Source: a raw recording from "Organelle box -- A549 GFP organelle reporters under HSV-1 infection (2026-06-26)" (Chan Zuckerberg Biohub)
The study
Live A549 human lung adenocarcinoma cells, each well carrying one GFP-tagged organelle marker, are left uninfected or given mCherry-tagged herpes simplex virus 1 (HSV-1) at MOI 3 and filmed on a spinning-disk confocal.

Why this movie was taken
It is one field of many in a systematic collection (for this marker, 32 infected fields in wells B2 and C2, and 9 uninfected fields in well A2), not chosen for what it shows. This field is from infected well B2. Top left: GFP-tagged H2BC21, a chromatin marker, as a maximum projection that may not span the cells' whole depth. Top right: label-free phase, one plane. Bottom left: the virus's mCherry, which fills infected cells, one plane. Bottom right: Hoechst (DNA), one plane. There are 7 frames, 3 h apart, from 0 to 18 h after virus was added; cells can move, divide or detach unseen between frames. Scale 0.352 µm per pixel. Fluorescence is shown at fixed contrast with gamma 0.7, and the brightest parts can saturate. Bleaching, drift and focus are uncorrected. Fields of one well may overlap and are not independent replicates.

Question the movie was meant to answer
Do the chromatin marker, DNA stain, cell shape and viral mCherry signal change over 18 h after HSV-1 is added, and if so when and in which cells?

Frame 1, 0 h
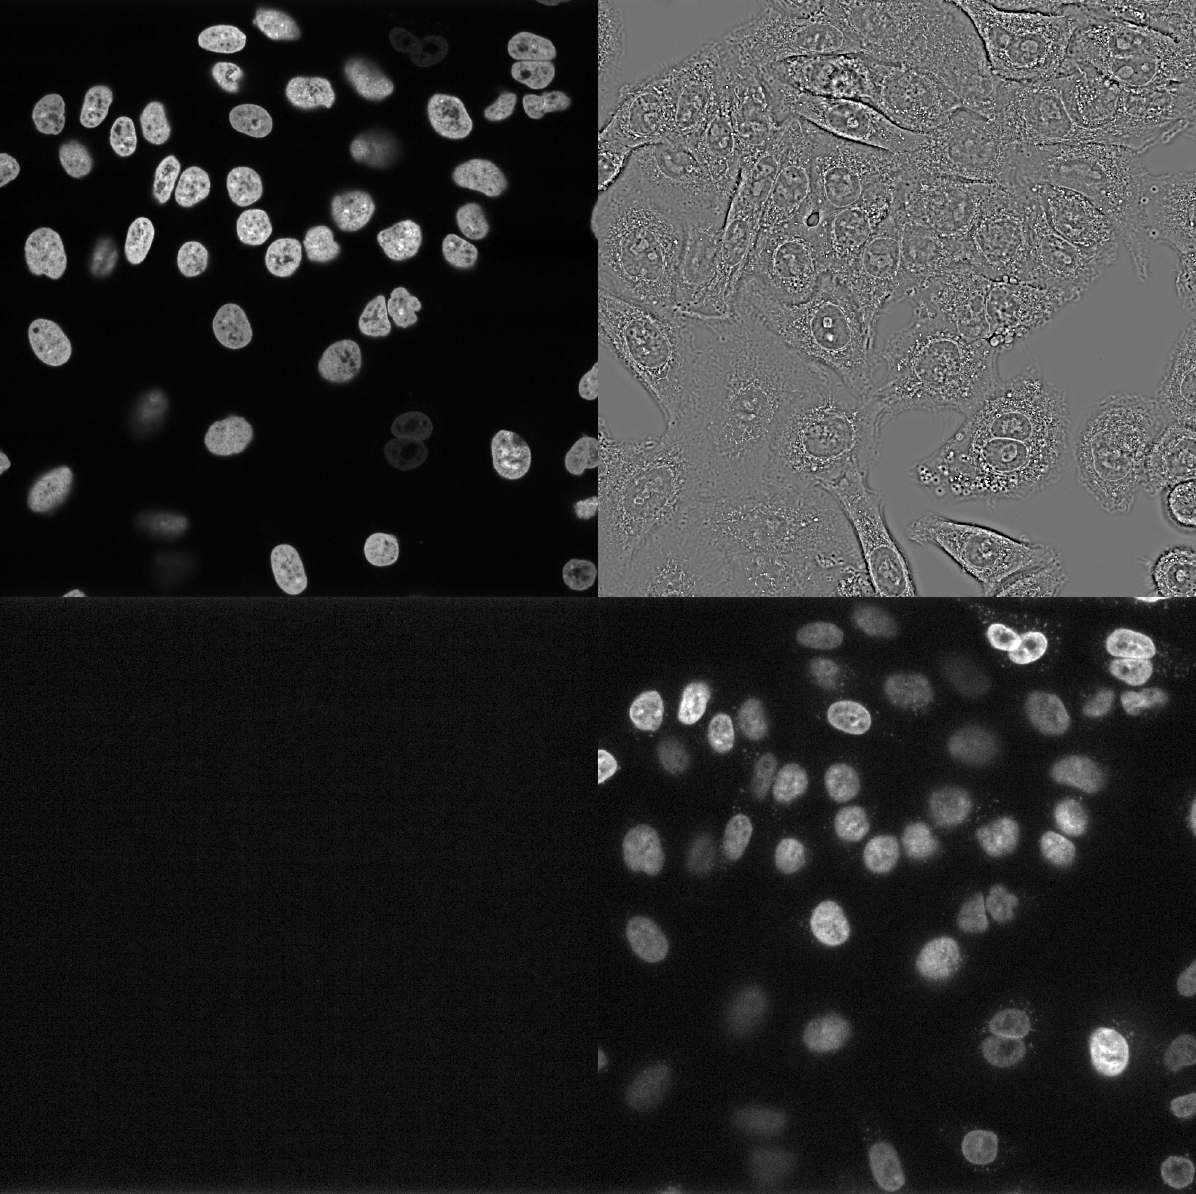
A549 cells, a lung adenocarcinoma line, grow here as a patchy epithelial sheet, and their nuclei are the ground on which this infection will play out. H2BC21 is a core histone H2B, so its GFP tag rides in nucleosomes and maps packaged host DNA, while Hoechst binds DNA directly. From other work, HSV-1 capsids dock at nuclear pores and inject their genome. Immediate-early, early and late genes then follow, and viral replication compartments grow in the nucleus, pushing host chromatin toward the envelope. The experiment asks when this happens and in which cells, with mCherry reporting viral gene expression. At MOI 3, roughly 95% of cells should receive infectious virus if it is distributed randomly.

At 0 h no cell shows mCherry above background, as expected before viral genes are expressed. Chromatin fills the smooth oval nuclei in a fine interphase texture, interrupted by dark holes that are probably mostly nucleoli, which phase also shows. Most cells are flat and spread; a couple at the sheet's edge are rounded, perhaps dividing or loosely attached. Two close nuclear pairs carry little H2B-GFP yet stain clearly with Hoechst, so they probably express little of the tag rather than lack DNA. These differences predate any visible infection.

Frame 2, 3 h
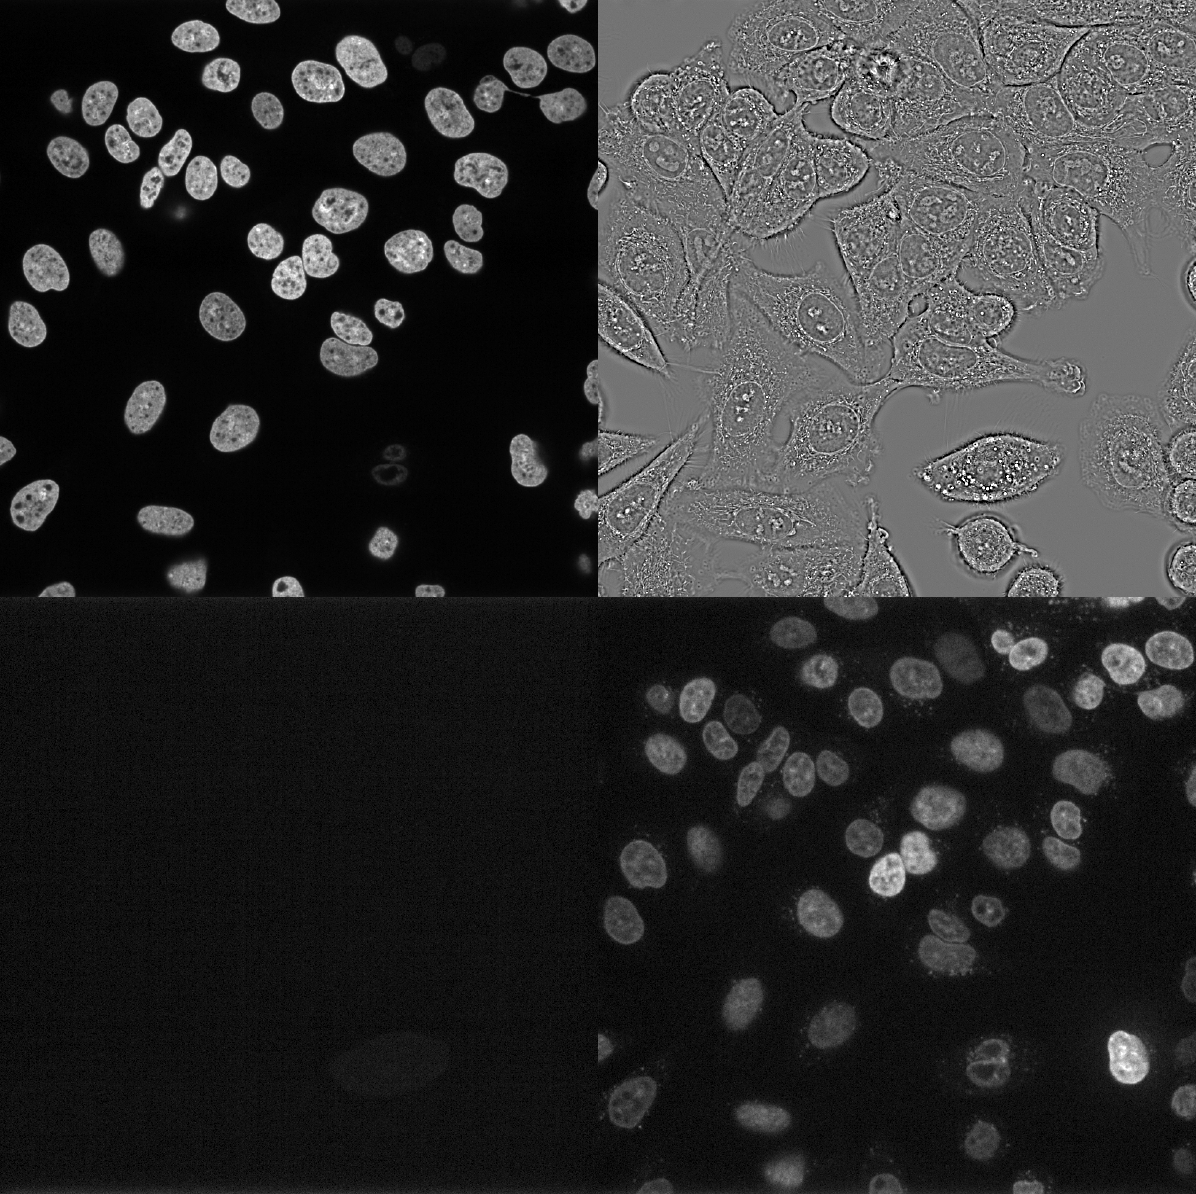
The infection shows itself first in one cell: the isolated binucleate cell at the sheet's edge, one of the low-H2B pairs noted at 0 h, now gives faint mCherry throughout its body, so viral gene expression has begun there. Both H2B and Hoechst now form rims around darker interiors in its two nuclei, so host DNA itself is beginning to be displaced. The nuclei also look smaller, by about a fifth in Hoechst and more in H2B, though the two markers disagree, so focus or cell movement may account for part of it. Growing viral replication compartments could hollow the nuclei, though 3 h is early (in Vero cells enlarged compartments form at about 4 h; PMC6832731) and general stress could contribute. The cell has also drawn in from a broad, vesicle-rich shape to a granular spindle.

Its neighbours show no mCherry, and most keep an interphase texture; their crisper holes partly reflect better focus. One nearby cell has rounded, leaving thin retraction fibres, so shape change here cannot by itself be read as infection. Near the upper edge, a fine H2B thread joins two separating nuclei, probably a chromatin bridge from an earlier faulty division.

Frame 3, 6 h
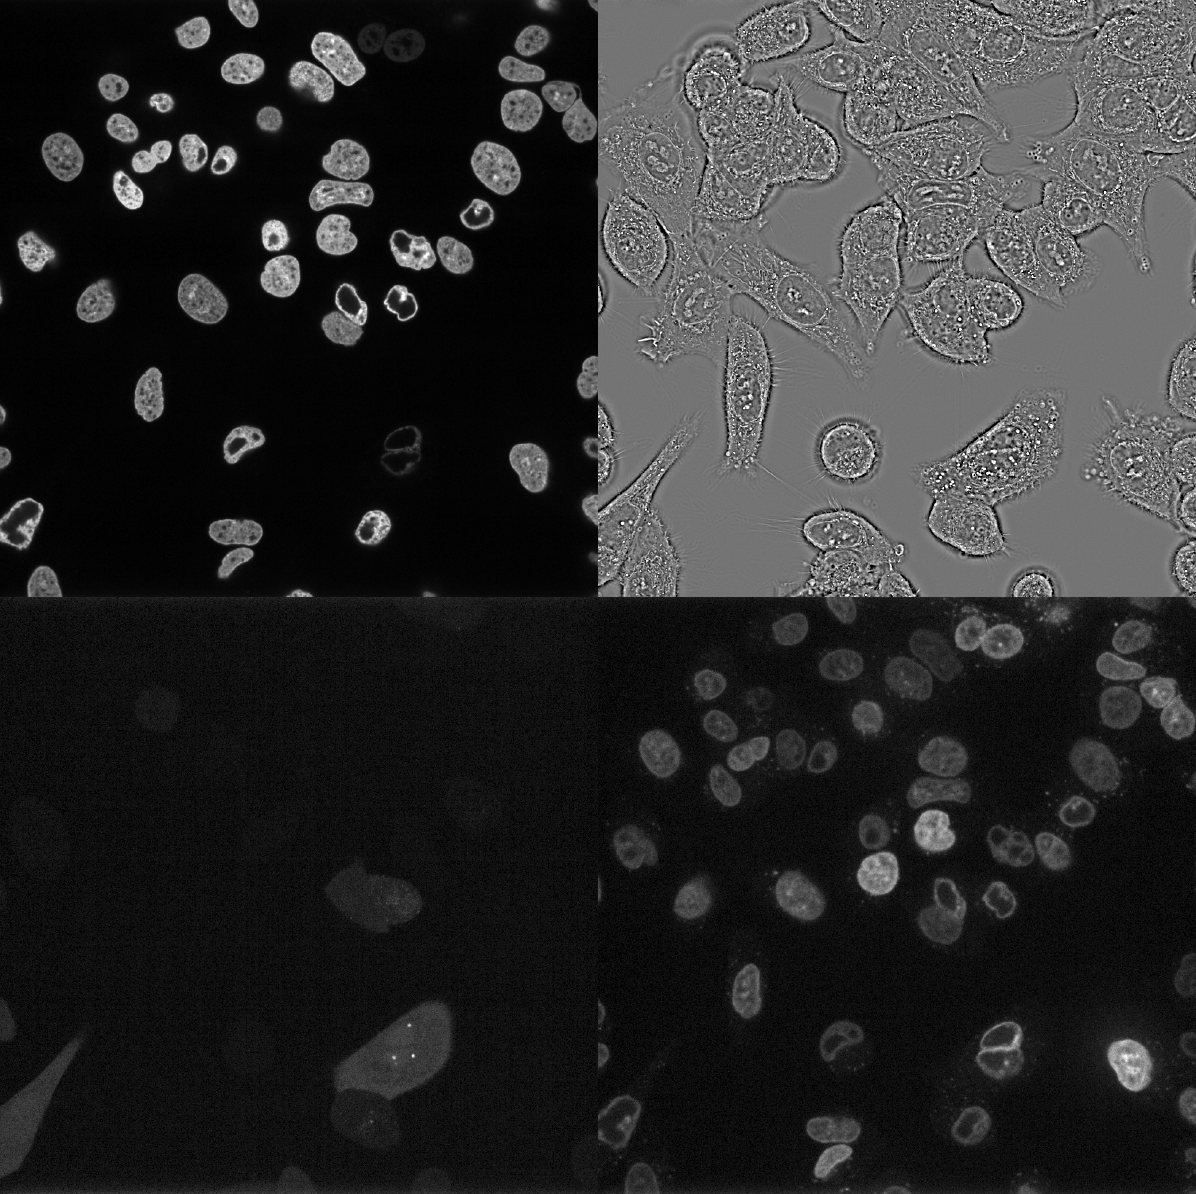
HSV-1 infection is now spreading through the population out of step, with host chromatin being pushed aside in many nuclei. About a dozen nuclei that were finely textured at 3 h now have large H2B-free cavities or a thin peripheral shell. Hoechst outlines many of the same cavities, so packaged host DNA, not just tagged histone, has probably been displaced by growing replication compartments.

The binucleate cell remains ahead: its mCherry is about five times brighter, with a few intense puncta of unknown nature, and its nuclei, near their 0 h size in Hoechst, are now thin shells around nearly empty interiors. That favours compartment growth over the stress I considered earlier. A spindle cell at the sheet's edge is nearly as bright, and weaker mCherry fills the binucleate cell's neighbour and a central pair, one of which is finely speckled. Other hollowed nuclei sit in cells with barely detectable mCherry, so chromatin change can be visible before strong reporter signal.

The sheet is also pulling apart: cells that covered about 85% of the field at 3 h now cover about 74%. The cell that was round at 3 h has respread against the binucleate cell, while a previously flat cell has rounded as its nucleus hollowed. Many neighbours keep interphase texture, perhaps reflecting later entry or slower progress.

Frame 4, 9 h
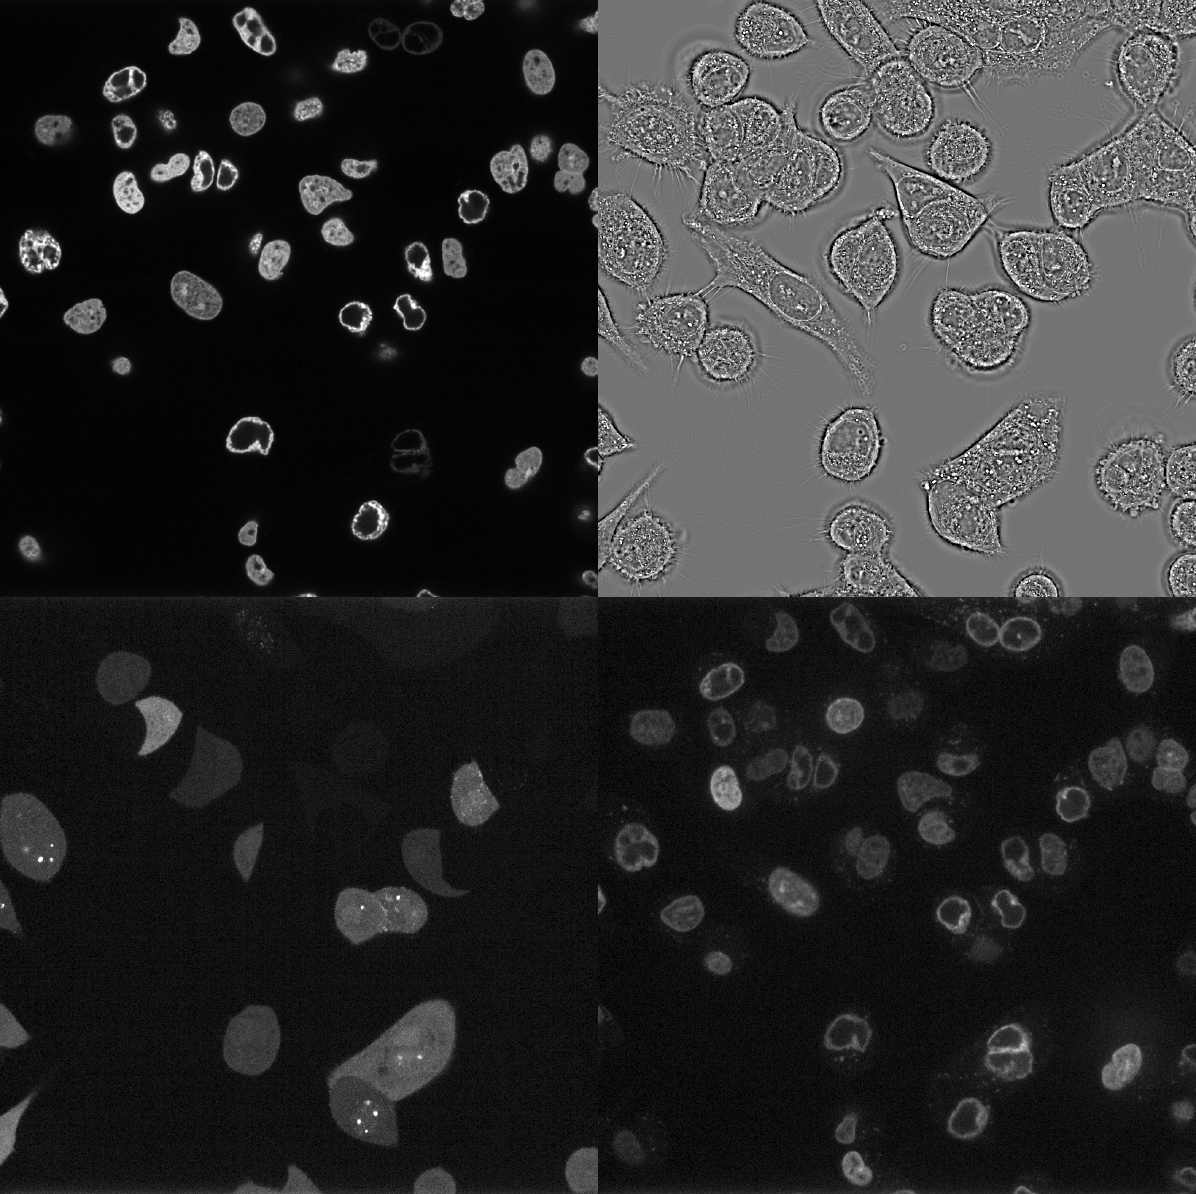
HSV-1 gene expression is now catching up with the nuclear damage seen at 6 h, as clear mCherry has spread from a handful of cells to well over a dozen. Several cells hollowed at 6 h with little reporter now fill with it, including the previously rounded cell, whose C-shaped chromatin has thinned to a shell. This supports the earlier order, with compartments probably growing before mCherry becomes conspicuous. Hoechst rims still match H2B rims, so host DNA is displaced along with its histone.

Bright mCherry puncta now appear in several infected cells, mostly over their nuclei. They may be intranuclear aggregates of viral product, though their identity remains unknown. In one adjoining pair, the hollowed cell carries mCherry while its partner stays dark with textured chromatin, so infection state differs even between touching cells.

The sheet, already opening at 6 h, keeps breaking up as many cells retract and round, including some without visible mCherry. Cells in two uninfected fields spread and covered more ground over the same hours, so infection of the culture probably drives the retraction. In dark cells, rounding may reflect early infection below reporter detection, or stress and lost neighbours.

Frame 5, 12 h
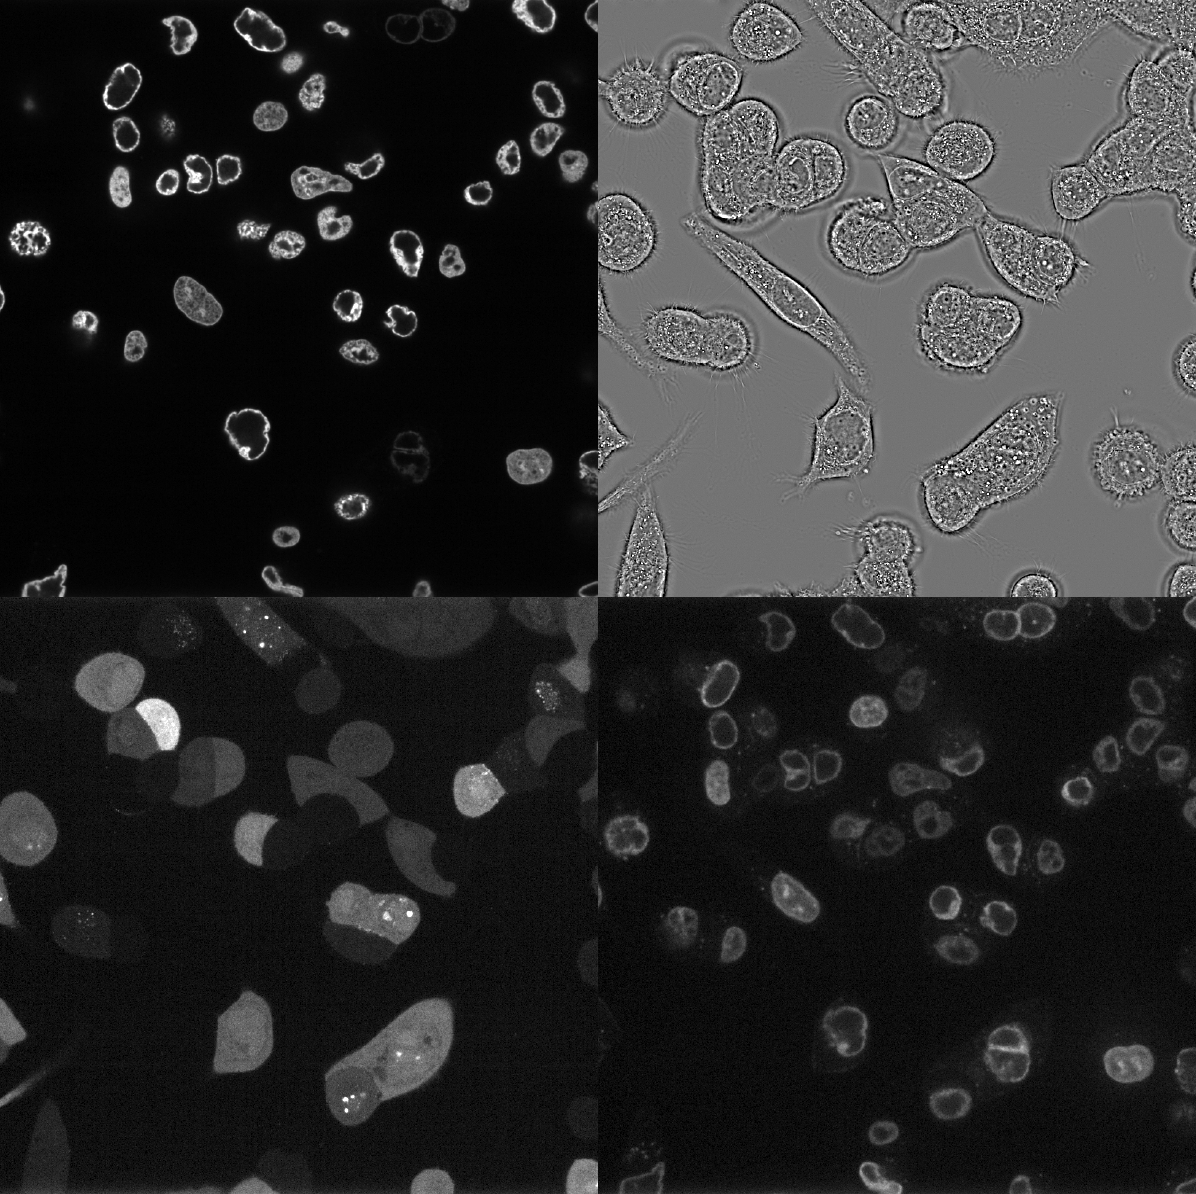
HSV-1 has now reached most cells in the field: mCherry fills many that were dark at 9 h, and earlier-infected cells mostly brighten. The cluster near the right edge moves together, as nuclei textured at 9 h become rims or hollow out, probably from growing replication compartments. The binucleate cell's hollow nuclei change little, but its mCherry rises by about a third, so viral product still accumulates there, more slowly than before.

Several newly positive cells show fine mCherry speckles over hollowed nuclei while the cell body is still dim. An elongated upper cell speckled at 9 h now has a few large, bright puncta, so speckles may precede puncta, perhaps by coalescing. This fits intranuclear viral aggregates without identifying them.

A second long spindle cell, in the middle of the field, and two rounded cells still lack clear mCherry and keep textured, Hoechst-bright chromatin, so they are probably uninfected or stalled early. Rounding is also not a fixed endpoint, since one oval infected cell with a chromatin shell has become angular and extended processes.

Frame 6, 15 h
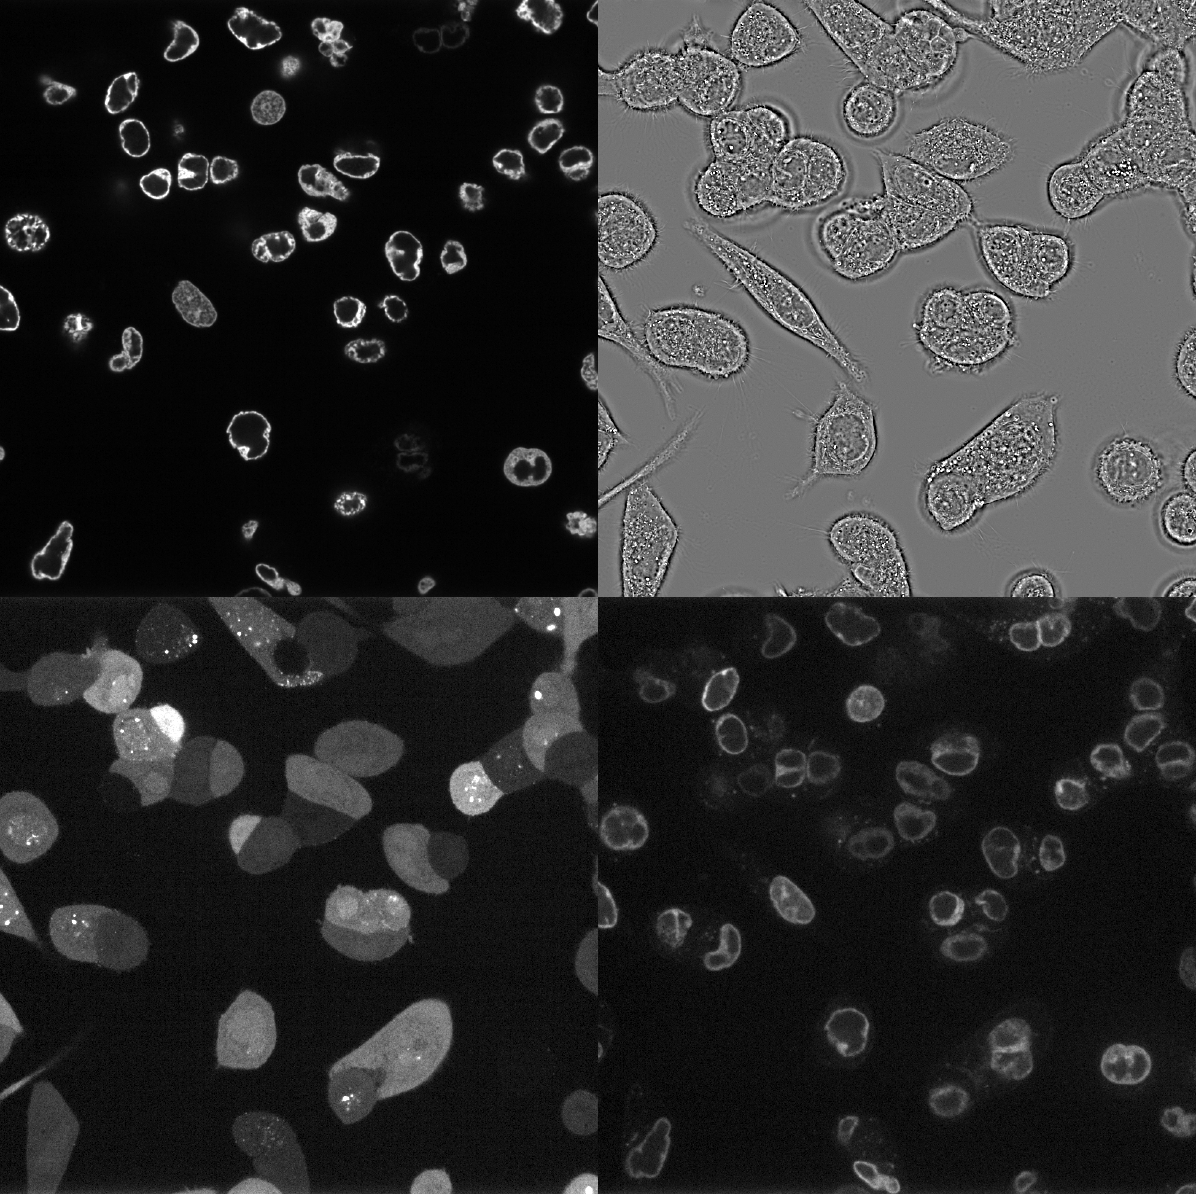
HSV-1 is now advancing in late cells, while most front-runners still gain mCherry, more slowly: the binucleate cell brightens by about a fifth, and its neighbour has levelled off. One of the rounded cells I called uninfected or stalled at 12 h was only delayed. Within 3 h, large cavities have opened in its textured chromatin, matched in Hoechst, while mCherry is only a trace, barely above background. This again suggests that compartments are already large when the reporter is still near its detection limit. Late entry, slow progress or virus from neighbours could explain its lag. The long central spindle cell and the other rounded cell still hold out.

Several cells that were dim at 12 h now fill with mCherry. Brightness steps sharply between touching cells, so they have probably not fused.

Cells finely speckled at 12 h now carry fewer, larger puncta, consistent with coalescence, but one early-infected cell with a few large puncta at 9 h now has a cluster of smaller ones as well. In the binucleate cell and central pair, puncta look weaker, through dispersal or by leaving the imaged plane.

One round infected cell has flattened into an oval around a hollow nucleus, so infected cells can still respread.

